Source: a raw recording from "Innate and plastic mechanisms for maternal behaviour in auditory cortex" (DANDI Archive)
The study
Isolated mouse pups emit ultrasonic distress calls, and virgin females can come to retrieve them while co-housed with a mother and litter. The authors imaged excitatory or inhibitory auditory cortex neurons while playing tones, pup calls, or calls made faster or slower, to ask how much call sensitivity is innate and how much depends on experience and oxytocin.

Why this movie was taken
It is one of many recordings, made at several stages of co-housing (baseline, first retrieval, later) to compare responses to sounds. Here virgin female NV54 (C57BL/6), tested for retrieval every 12 h, was imaged in vivo 24 h after first retrieving pups. Pup calls with changed inter-syllable intervals were played; sound times are not stored, so no event can be tied to a call. Two-photon imaging, one grey panel: a calcium indicator (type not recorded) in excitatory neurons, brighter as calcium rises with firing. Excerpt of raw frames 694-927 of 1220, about 0.26 s apart, 0 to 59.14 s; 3-frame running mean (0.8 s), which blurs fast changes; light smoothing, fixed contrast. No motion or bleaching correction, so shifts of the tissue or focus can mimic brightness changes. Scale not recorded; orientation may be rotated or mirrored.

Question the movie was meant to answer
Do excitatory neurons change in brightness while tempo-morphed pup calls are played, and if so which ones and when?

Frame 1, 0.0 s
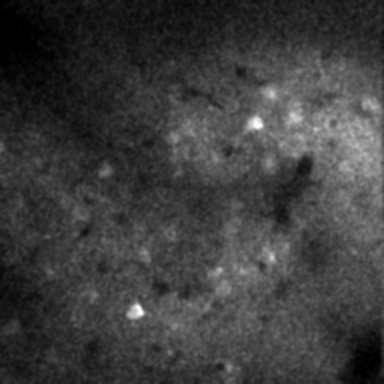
Excitatory neurons of the auditory cortex lie here in their natural mesh of axons and dendrites (neuropil), fed by blood vessels. When such a neuron fires, calcium enters through voltage-gated channels, binds the indicator and brightens the cell; brightness then decays over roughly a second or more as calcium is pumped out, so it reports bursts better than single spikes. In awake rat auditory cortex a given sound drives high firing in less than 5% of neurons at any instant [PMC2214813], so sparse, changing subsets are to be expected. The experiment asks whether, a day after this female first retrieved pups, her neurons respond to calls whose syllable timing has been altered. In other co-housed virgins, left auditory cortex responses to pup calls rise up to the onset of retrieval and are lower again 24 h after it [PMC8387235].

At this moment most of the network looks quiet or only weakly active: a few dim cell bodies barely rise above the diffuse neuropil glow. Two compact somata, far apart, are much brighter. They may be firing, but one frame cannot separate that from heavy indicator expression or chronically high calcium in an unhealthy cell; only a later rise or fall would favour activity. The dark elongated gap between the neuropil patches is probably a vessel, which carries no indicator and shadows tissue beneath it.

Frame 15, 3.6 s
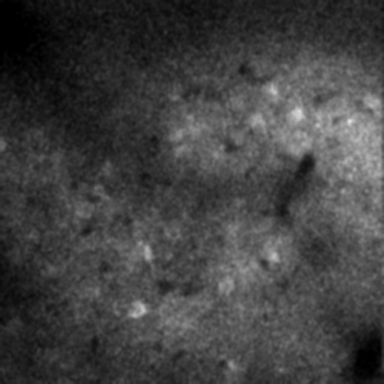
The two brightest neurons lose signal over these 3.6 s, in step with each other. The one in the upper neuropil patch fades gradually almost to the level of its surroundings, and the lower one ends as a dimmer cell with a darker interior. Calcium clearance after a burst that began before this excerpt would produce such a decline, as pumps return calcium to the outside and to internal stores.

A slow shift in depth would do the same, and there is evidence for one: the vessel shadow becomes narrower and straighter, the tissue slides slightly, a faint soma on the far side of the network disappears, and an elongated profile above the lower bright neuron appears by about 3.1 s. The lower cell's dark centre may be its nucleus, where many indicators are excluded, coming into the plane.

A close neighbour of the upper neuron holds or slightly gains brightness, so dimming is not uniform. No clear new firing response stands out.

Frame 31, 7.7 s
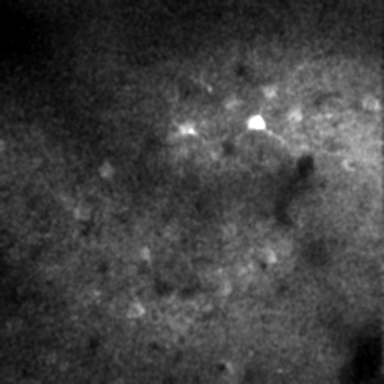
Different excitatory neurons fire in succession, giving the first convincing responses of this excerpt. By 4.4 s a triangular, pyramidal-looking soma left of the neuropil patches emerges from background, and the elongated profile above the lower bright neuron brightens along with a thin process. Both then fade over about 3 s while the vessel shadow stays nearly constant, the fast rise and slow decay expected of calcium influx followed by clearance. I earlier took that elongated profile as evidence of a depth shift; it is better read as an active neuron.

A second group follows in the upper patch. One soma rises by 6.9 s and is intensely bright at 7.7 s, with a process lit beside it, probably a dendrite filled by back-propagating spikes; a second soma joins by 7.7 s. The vessel shadow broadens again then, so refocusing may contribute, but nearby somata barely change, favouring sparse bursts. Calls or spontaneous activity could drive either group.

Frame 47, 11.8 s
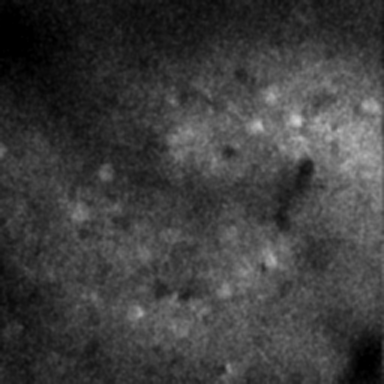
The upper-patch burst winds down as its two neurons clear calcium at different rates. The soma that joined last drops sharply by 8.4 s and nearly merges with the neuropil by 10.5 s. The brightest one stays intense through 9.0 s, then falls to a modest glow by 10.5 s and changes little afterward. Its early decay may be hidden, because its brightness probably exceeds the display range. A longer or stronger spike train in this cell would explain the difference, though the vessel shadow also changes shape by 8.4 s, so a focus shift could have hastened the other cell's loss.

The bright cell's process fades by about 9.7 s, before its soma settles. Thin dendrites generally clear calcium faster because they have more membrane per volume, but leaving the focal plane would look similar.

The neighbour on the vessel side holds its signal and looks slightly brighter at the end, too weakly to call a response. No comparably strong new burst replaces the fading pair, which fits sparse, brief firing.

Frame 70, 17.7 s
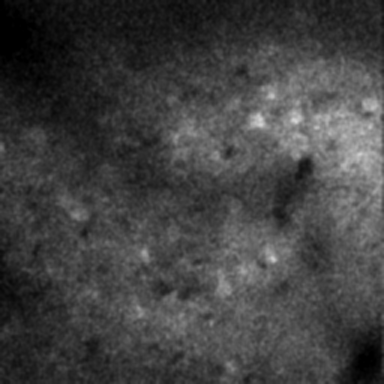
The elongated neuron above the lower bright cell fires again, about 8 s after its first response, but now with a different partner. By 12.8 s calcium lights its soma and descending process together with a neuron at the far left, whose ascending and side dendrites give it a pyramidal outline; a rounder soma touches it. The left triangular neuron, which lit with the elongated one at 4.4 s, stays dim. Two small separate profiles, one at the upper patch's edge and one near the bottom, brighten too; these are probably dendrite segments. The far-left cell's dendrites fade within about 2 s. The elongated soma partly clears by 14.6 s, then rises again at 15.3 s to nearly its earlier level, so it probably fired twice about 2.5 s apart. Shared input, perhaps call-driven, could recruit these cells, but the partners are not fixed.

Movement remains a rival: the tissue slips sideways near 12 s, just as these processes appear. The lower bright neuron completes a decline that began at 0 s and settles near a low level by about 13 s, as slow calcium clearance or a gradual focus change would produce. The upper-patch soma farther from the vessel nearly disappears by 15.6 s, then brightens abruptly at 17.7 s, through either a new burst or a return to focus. Its vessel-side neighbour stays visible throughout.

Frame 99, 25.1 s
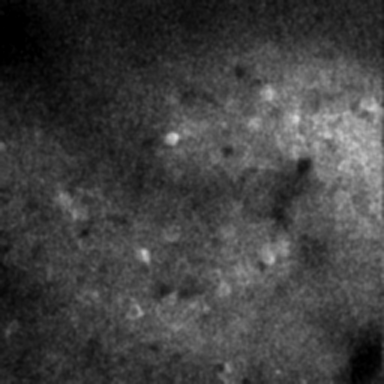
Excitatory neurons fire one after another in the busiest stretch so far. The upper-patch soma farther from the vessel, already rising at 17.7 s, becomes intensely bright by 18.9 s with two processes lit, stays so at 20.2 s, then decays to near background by 25.1 s. That settles my earlier doubt: the rise was probably a burst's onset, not a return to focus, since the vessel shadow and neighbouring somata change little.

As it clears calcium, a previously indistinct soma at the patch's outer edge, away from the vessel, flares by 21.5 s, dips, rises again near 23.6 s and is fading but still bright at 25.1 s. A long, thin neurite in the lower network lights up around 20.2 s and is gone by 21.5 s.

At 22.5 to 23.0 s the neuron just below the vessel fires a brief burst: its soma stands out sharply while calcium fills a descending dendrite and a long oblique one, and all fade within about 1 s. By 23.8 s the far-left pyramidal cell, with its ascending dendrite, and the elongated neuron light together again, about 11 s after their first joint response, and the elongated one fades more slowly. The triangular neuron stays dark. A repeat of this pair, beside a third cell firing within the same second, strengthens the case for shared input, from calls or a spontaneous network event.

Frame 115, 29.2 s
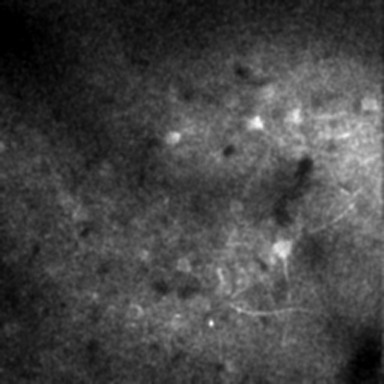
The network goes quiet for about 2 s, then several excitatory neurons and long dendrites load calcium almost together. While the elongated neuron keeps fading, the triangular soma left of the upper patch brightens weakly and alone at 27.1 s and is gone by 29.2 s. This is the cell that lit with the elongated neuron at 4.4 s, so those two are not tightly locked.

The upper-patch soma farther from the vessel rises slowly from 27.1 s and is intense at 29.2 s, about 11 s after its last burst. Processes in both patches light by 28.4 s. By 29.2 s the neuron just below the vessel, which burst briefly at 23 s, flares again with its descending dendrite, and the long curved neurite seen at 20.2 s sharpens below it. Dendrites lit this far along probably carry back-propagating spikes or local dendritic spikes.

Near-synchrony suggests shared input, call-driven or spontaneous. The vessel shadow also kinks at 29.2 s, so refocusing may sharpen some processes, but stable neighbouring somata favour firing.

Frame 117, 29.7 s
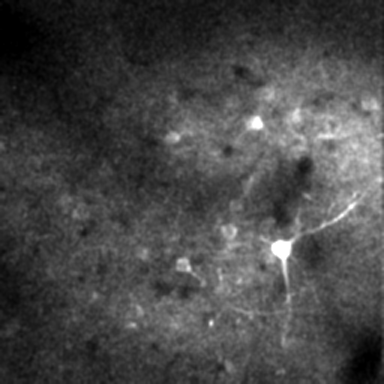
The neuron just below the vessel fires its second burst within 7 s, and this one is the most intense response so far. Its soma jumps from moderate glow to saturation within about 0.25 s and stays there at 29.7 s, while calcium fills its dendrites: the descending one, a short one on the opposite side from the dark gap, and a long oblique one. That oblique branch, briefly lit from this soma at 23 s, was an isolated segment at 29.2 s and is now continuous with the soma again. Back-propagating spikes opening dendritic calcium channels probably light the whole arbor, although frame averaging hides where calcium rose first.

The upper-patch neuron stays intense, and two dimmer somata in the lower network gain signal, one ring-like with a dark, probably nuclear centre. The long curved neurite fades meanwhile, so it probably belongs to another cell. The vessel shadow also changes shape, so refocusing may explain these weaker changes, but hardly such a large rise in one neuron.

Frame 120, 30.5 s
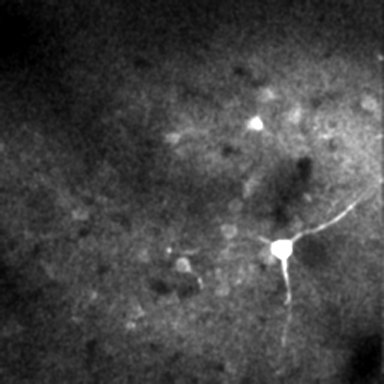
The neuron below the vessel holds a high calcium load rather than starting to recover. Its soma stays saturated for the whole 0.8 s, so continued spiking, slow extrusion or bound indicator could all keep it there, and a decline above the display limit would be hidden. The arbor is already changing: the oblique dendrite brightens near the soma while its far portion dims, and the short dendrite and upper descending one sharpen. Faster clearance in thin distal branches could contribute, but a slight depth shift probably does too. The dark round area beside the soma becomes better defined, and a fine process above the neuron gives way to a faint rounded profile.

The upper-patch neuron also stays intense as its process fades. The ring-like soma loses signal and its clear dark centre, so its earlier gain may have been refocusing. The long curved neurite disappears, while a punctum and short process emerge near the other dim lower soma, too briefly to call firing. No new strong somatic burst joins.

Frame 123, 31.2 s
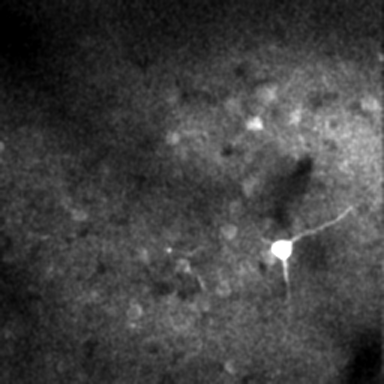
The burst neuron's dendrites are now losing calcium signal while its soma stays saturated. The oblique dendrite dims along its length and its far end disappears. The descending one fades from the tip inward, its distal stretch nearly gone by 31.0 s, and the short one weakens too. Thin branches, with more membrane per volume, would be expected to clear calcium first, so the neuron has probably stopped its strongest firing, although the saturated soma cannot confirm this.

A small depth shift probably exaggerates the loss: over the same 0.8 s the dark round area beside the soma blurs, the vessel shadow fills out, and faint ring-like somata emerge in the lower network. Those rings look like resting cells with dark nuclei entering the plane, not new responders.

The upper-patch neuron, intense since about 29.2 s, visibly dims from 31.0 s, consistent with the start of its own recovery. No new strong burst appears.

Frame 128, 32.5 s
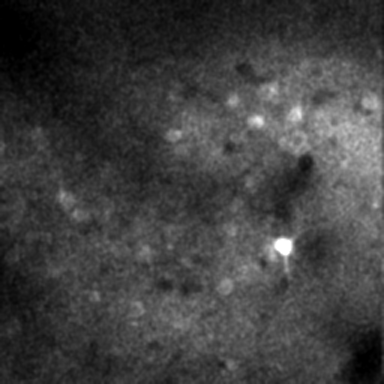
The burst neuron is probably still clearing calcium, but a shift in imaging depth now explains much of the apparent loss. Its oblique dendrite fades almost entirely by 32.5 s, the descending one shrinks to a short stub, and the saturated soma becomes smaller and rounder as the dendrite bases disappear. Calcium extrusion could do all this, yet unrelated structures change alongside: the small ring-like soma on the burst cell's vessel side and the lower network's punctum and process fade, a ring of resting-looking cells sharpens at the vessel's upper end, and dark vascular profiles emerge near the top and below the descending dendrite. That weakens my earlier reading of dendrite-first clearance.

The upper-patch neuron holds its reduced signal, so its recovery has slowed. Its vessel-side neighbour and another upper soma gain modestly, and an elongated profile appears at the network's far left from about 32.0 s. With the plane moving, none is a secure new response.

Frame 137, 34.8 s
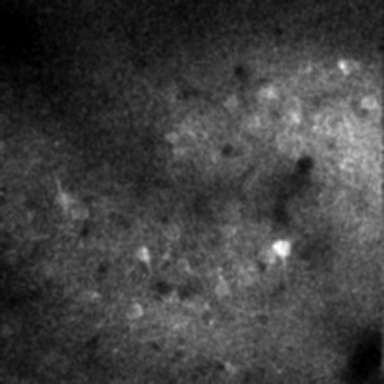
The burst neuron below the vessel is finally recovering. Its soma drops just below the display limit by 34.8 s, about 5 s after saturating, and internal shading reappears while its dendritic stub fades. That long plateau suggests prolonged spiking or a very large calcium load, although the true peak is hidden. The upper-patch neuron also resumes clearing and nearly merges with the neuropil by 34.8 s. Its vessel-side neighbour gains slightly until about 33.3 s, then dims.

Activity may be passing to other cells. The elongated neuron brightens from 34.1 s with its fine descending process, while the far-left pyramidal cell, rising since about 32 s, shows its ascending dendrite: the same pair as at 12.8 and 23.8 s, again about 11 s later. A compact soma not seen before, beyond the vessel at the far margin of the bright neuropil, flares at 34.3 to 34.8 s.

Depth is shifting too, and the tissue slides sideways from about 33 s. The resting ring at the vessel's upper end blurs as a rounded lower cell becomes triangular, so refocusing could sharpen these processes and hasten the upper neurons' fading. The far-margin flare is the strongest candidate response, but it still needs a decay to confirm it.

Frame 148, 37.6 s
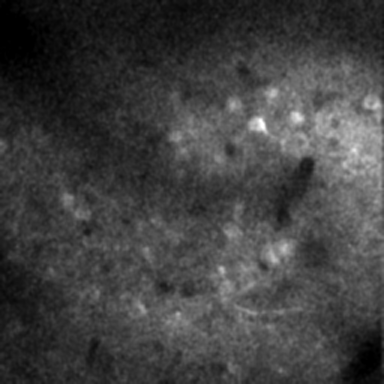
The burst neuron below the vessel completes most of its recovery: its soma falls from near saturation at 34.8 s to roughly its neighbour's level by 37.6 s, as calcium extrusion outpaces entry. The soma at the far margin of the neuropil, beyond the vessel, also fades, largely by 36.4 s, giving its flare the decay I wanted and making a brief burst more likely.

In the lower network, the long curved neurite lights at 35.3 s, as it did at 20.2 and 29.2 s, dims by 37.1 s and partly returns at 37.6 s. Its independence from the fading soma supports its belonging to another cell. A compact bright profile with a short process glows nearby from about 35.3 to 36.6 s, probably a dendrite crossing the plane.

The upper-patch neuron farther from the vessel then flares abruptly at 37.6 s with a short process, about 9 s after its last burst. The vessel shadow straightens and a resting ring sharpens, so refocusing may contribute, but neighbouring somata gain far less, favouring renewed firing.

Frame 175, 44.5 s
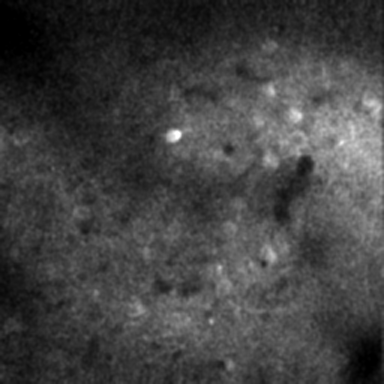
The upper-patch neuron farther from the vessel completes another burst and recovery while the patch's outer-edge neuron, which fired at 21.5 s, fires in its place. The first cell stays intense through 38.9 s, dims from 39.9 s and nearly joins the neuropil by 43.5 s. This gradual clearance supports the 37.6 s flare as real firing, especially since its vessel-side neighbour keeps its signal.

The outer-edge neuron brightens by 38.9 s as a ring with a darker, probably nuclear centre, sinks to a modest glow by 42.2 s, then climbs again to an intense, filled soma at 44.5 s. Two calcium loads about 5 s apart suggest renewed spiking, although the filled-in centre could reflect near-saturation or a slightly different plane. Because the two neurons overlap at first but the second rise is the edge cell's alone, they are not tightly coupled.

A soma near the top, dark until now, loads calcium from 42.2 s, peaks at 42.8 s as a sharp ring with a pointed process base, and has largely faded by 44.0 s. Neighbouring somata hold steady and the tissue is still at its onset, so a brief burst is likely. A soma beside the vessel's upper end appears at 44.5 s as the tissue shifts, faint enough for refocusing to explain. Below the vessel, the burst neuron subsides nearly to its resting level by 42.5 s.

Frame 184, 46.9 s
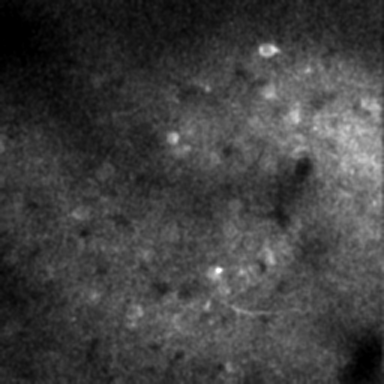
Activity passes from the outer-edge neuron to dendrites in the lower network, then to a soma near the top. The outer-edge cell clears calcium from near-saturation at 44.5 s to a modest glow by 46.9 s, so its second rise was probably another real burst. A short process beside it peaks around 45.6 s as the soma already fades, so it may belong to another cell.

By 45.1 s the long curved neurite lights with an oblique process that meets it and a compact punctum above. The branches dim by about 46.1 s, the curved one partly returning, while the punctum stays bright against a dim round soma. Shared calcium entry through one arbor is possible, but so are separate dendrites crossing.

The top soma, which burst briefly at 42.8 s, loads calcium again from 45.1 s, reaching a higher peak at about 46.6 s as a bright ring with the same pointed process base. Its dark centre is probably the nucleus. Renewed spiking about 4 s after the first burst would explain this. Refocusing may add to it, since the soma beside the vessel's upper end fades early, but neighbouring somata gain little, favouring firing; a decay would confirm it.

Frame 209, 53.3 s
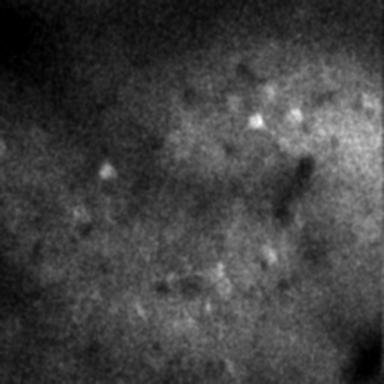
Several excitatory neurons fire in turn, and a set of lower dendrites briefly loads with calcium again. The top soma fades steadily from 46.9 s to near background by 51.2 s, supplying the decay that makes its burst convincing. The upper-patch neuron farther from the vessel then flares by 48.9 s with two processes lit, clears partly from 51.2 s and begins to rise again at 53.3 s. Its strong bursts fall roughly 8 to 11 s apart, which suits either recurring sounds or a slow internal rhythm. The left triangular neuron flickers at 47.9 s, then loads more strongly from 50.2 s with an ascending process and dims by 53.3 s.

At 52.2 s the lower punctum, the long curved neurite and several oblique branches light together, much as at 45.1 s, then vanish within about 1 s. Their convergence and repeated joint lighting favour one arbor over separate crossing dendrites; the punctum may be its trunk cut across, perhaps from a deeper cell. Against this, the punctum brightens at 49.3 s while the branches stay dim. Their onset comes while the tissue is steady, which favours real calcium entry, but the plane shifts at about 53 s, so their loss mixes clearance with movement. The vessel-side neighbour gains modestly by the end.

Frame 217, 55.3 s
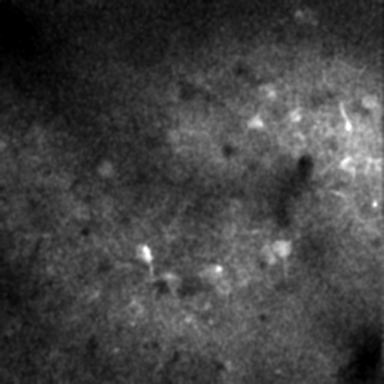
The neuron below the vessel fires its third burst, about 25 s after the long one began, and again briefly. Its soma appears as a ring by 54.0 s, nears the display limit at 54.3 to 54.5 s, then falls to a moderate glow by 55.3 s, with none of the 5 s plateau that began at 29.4 s; it resembles the short burst at 23 s. Calcium fills the same oblique and descending dendrites, which supports tracing both to this cell. A shorter spike train would load less calcium and let pumps restore it sooner.

Just before, the upper-patch neuron reloads to near saturation at 53.5 to 54.0 s, only about 5 s after its last burst, then clears calcium. The lower punctum also brightens, without its branches, and slowly fades. By 55.0 s the elongated neuron flares with its descending process. The left triangular neuron is fading then, so their earlier joint response was not a fixed pairing.

At 55.3 s several neurites beyond the vessel light almost together, suggesting shared input or one arbor. The tissue slides near 53.5 s, the vessel shadow bends and a nearby resting ring blurs, so refocusing may contribute to the upper-patch rise, though that cell gains more than its vessel-side neighbour.

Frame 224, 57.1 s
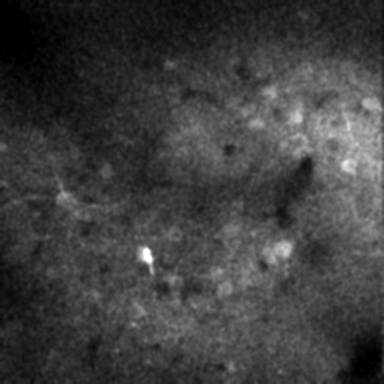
The dendrites beyond the vessel reach peak calcium load at 55.6 to 55.8 s, and most of the thin branches vanish by 56.3 s. Such a fast loss, with the vessel shadow changing shape, suggests that the plane moved off them as well as calcium being cleared. The bulb-ended dendrite above them fades steadily to 57.1 s, as extrusion predicts, and the compact profile left among the branches dims to a ring, so it is probably a soma. Real firing therefore seems likely, although one shared arbor remains unproven.

Activity then appears across the network. At the far left the pyramidal cell, with its ascending and two lateral dendrites, emerges by 56.3 s and persists while the elongated neuron loads further, its soma saturated and its descending process bright by 57.1 s, which suggests continued spiking. These are the same two cells that lit together near 12.8, 23.8 and 34 s. A second soma touching the upper-patch neuron brightens at 55.8 to 56.1 s and is nearly gone by 57.1 s. The burst neuron below the vessel brightens again at 56.6 s to roughly four-fifths of its 54.5 s level, then declines. The tissue shifts near 56 s and a nearby resting ring sharpens, so refocusing may contribute to both. The lower punctum is gone by 56.3 s.

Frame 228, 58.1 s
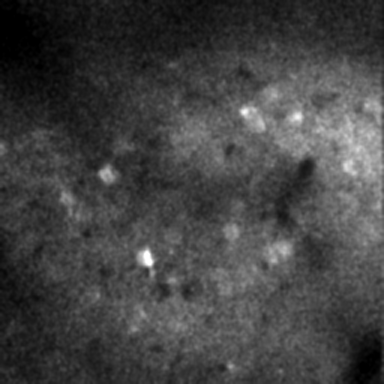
Several somata load calcium while the imaging plane shifts through the tissue. Left of the upper patch, a soma barely visible at 57.1 s rises by 57.6 s and stays lit as a ring around a darker, probably nuclear centre; it lies where the left triangular neuron does. In the upper patch, an elongated profile brightens at 57.9 s with its outer end brightest at 58.1 s. That outer end sits where a second, touching soma lit at 55.8 s, so the outline is probably two cells: the outer one loading strongly again, and the neuron farther from the vessel beginning to recover signal, about 4 s after its reload at 53.5 s and 9 s after its 48.9 s burst.

Refocusing clearly contributes: the far-left pyramidal cell loses its lateral dendrites by 57.6 s, a rounded lower-network soma sharpens, the pair below the vessel dims and the vessel shadow softens. The upper-patch rise exceeds these changes, so firing is likely; the left soma is less certain. Both need a decay to confirm them.

The elongated neuron's soma stays saturated as its process fades at 58.1 s, so its calcium load persists, but clearance and refocusing cannot be separated in the process.

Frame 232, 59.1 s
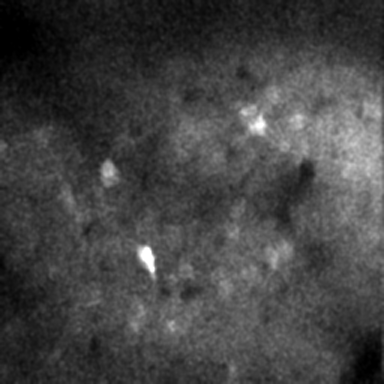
The elongated neuron keeps taking on calcium as the excerpt ends: its saturated area spreads across the soma by 58.4 s, its descending process fills by 58.9 s and a fine oblique neurite appears on the opposite side. This favours continued spiking, although the fine neurite is lost again by 59.1 s, when the plane moves.

The upper-patch profile separates clearly into two touching somata by 58.6 s. The outer one dims by 59.1 s as the inner, triangular one, the cell that has burst repeatedly, brightens, suggesting staggered bursts, or a plane sliding from one cell to the other.

The soma left of the upper patch turns triangular with thin processes by 58.9 s, so it is the left triangular neuron, active again alongside the elongated one. Its signal gains by about a third over this second while nearby resting somata and the vessel-side neighbour fade, so renewed firing is plausible. The largest tissue movement of the excerpt falls between 58.4 and 59.1 s, however, and no decay can be seen, so refocusing is not excluded. Excitatory neurons clearly burst in changing subsets, but nothing here ties those bursts to calls.

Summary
When excitatory neurons of the auditory cortex spike, calcium enters through voltage-gated channels, brightens the indicator and is then pumped out. Over 59 s, small, changing subsets fired against a mostly quiet neuropil. Two neurons bright at 0 s dimmed from the start, the lower one until about 13 s. The elongated neuron lit with a triangular one near 4.4 s, then with a far-left pyramidal cell near 12.8, 23.8, 34 and 56 s. One upper-patch neuron burst repeatedly, near 7, 18, 29, 37.6 and 48.5 s, reloaded at 53.5 s and was rising again from 58 s. The neuron below the vessel fired briefly at 23 s, gave the largest response from 29.4 s, filling its dendrites, staying saturated for about 5 s and recovering by 37.6 s, and fired briefly again near 54 s. An outer-edge neuron fired near 21.5, 39 and 44.5 s, a different far-margin cell once near 34.5 s, and a top neuron near 42.8 and 46.6 s. Dendrites lit briefly, notably at 45.1 and 52.2 s. The elongated neuron was still saturated at the end. Tissue or depth shifts recurred, clearest near 12, 30 to 34, 53 and 56 to 59 s.

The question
The movie answers this partly. Excitatory neurons do change in brightness, and the secure cases are those that rose and decayed while neighbours changed little: the neuron below the vessel (three bursts, with the same dendrites filling each time), the upper-patch neuron, the outer-edge neuron (intense at 44.5 s, modest at 46.9 s) and the top neuron (46.9 s, faded by 51.2 s). The elongated neuron's rise at 59.1 s is strong but has no decay yet. Weaker changes may be refocusing. Whether altered call timing drove any of them cannot be answered: sound times are missing, and there is no silent or unmorphed comparison.

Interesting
1. The upper-patch neuron's main bursts come about every 9 to 11 s, apart from the extra rise at 53.5 s. In a second recording of the same field and stage, also with tempo-morphed calls, the neuron in that position again bursts about every 9 to 11 s, so the spacing is probably not chance. It could follow the sound schedule or a slow internal rhythm. I am fairly sure of the spacing and unsure of the cause. Stimulus logs and silent recordings would separate these.

2. The neuron below the vessel has one burst with a plateau of about 5 s, flanked by brief ones about 6 s before and 25 s after. Different spike trains or inputs could explain this. The difference is clear, but saturation hides the largest peak. Unclipped data with targeted electrical recording would test it.

3. In the lower network a curved neurite lights near 20, 29, 36, 45 and 52 s, at 45 and 52 s together with a punctum and converging branches, with no soma clearly attached. They may be one arbor of a deeper cell carrying back-propagating or dendritic spikes, although the punctum also brightens without the branches, at 49.3 and 54 s. I am moderately sure they fired, less sure of the shared origin. Fast volumetric imaging with sparse labelling could trace it.

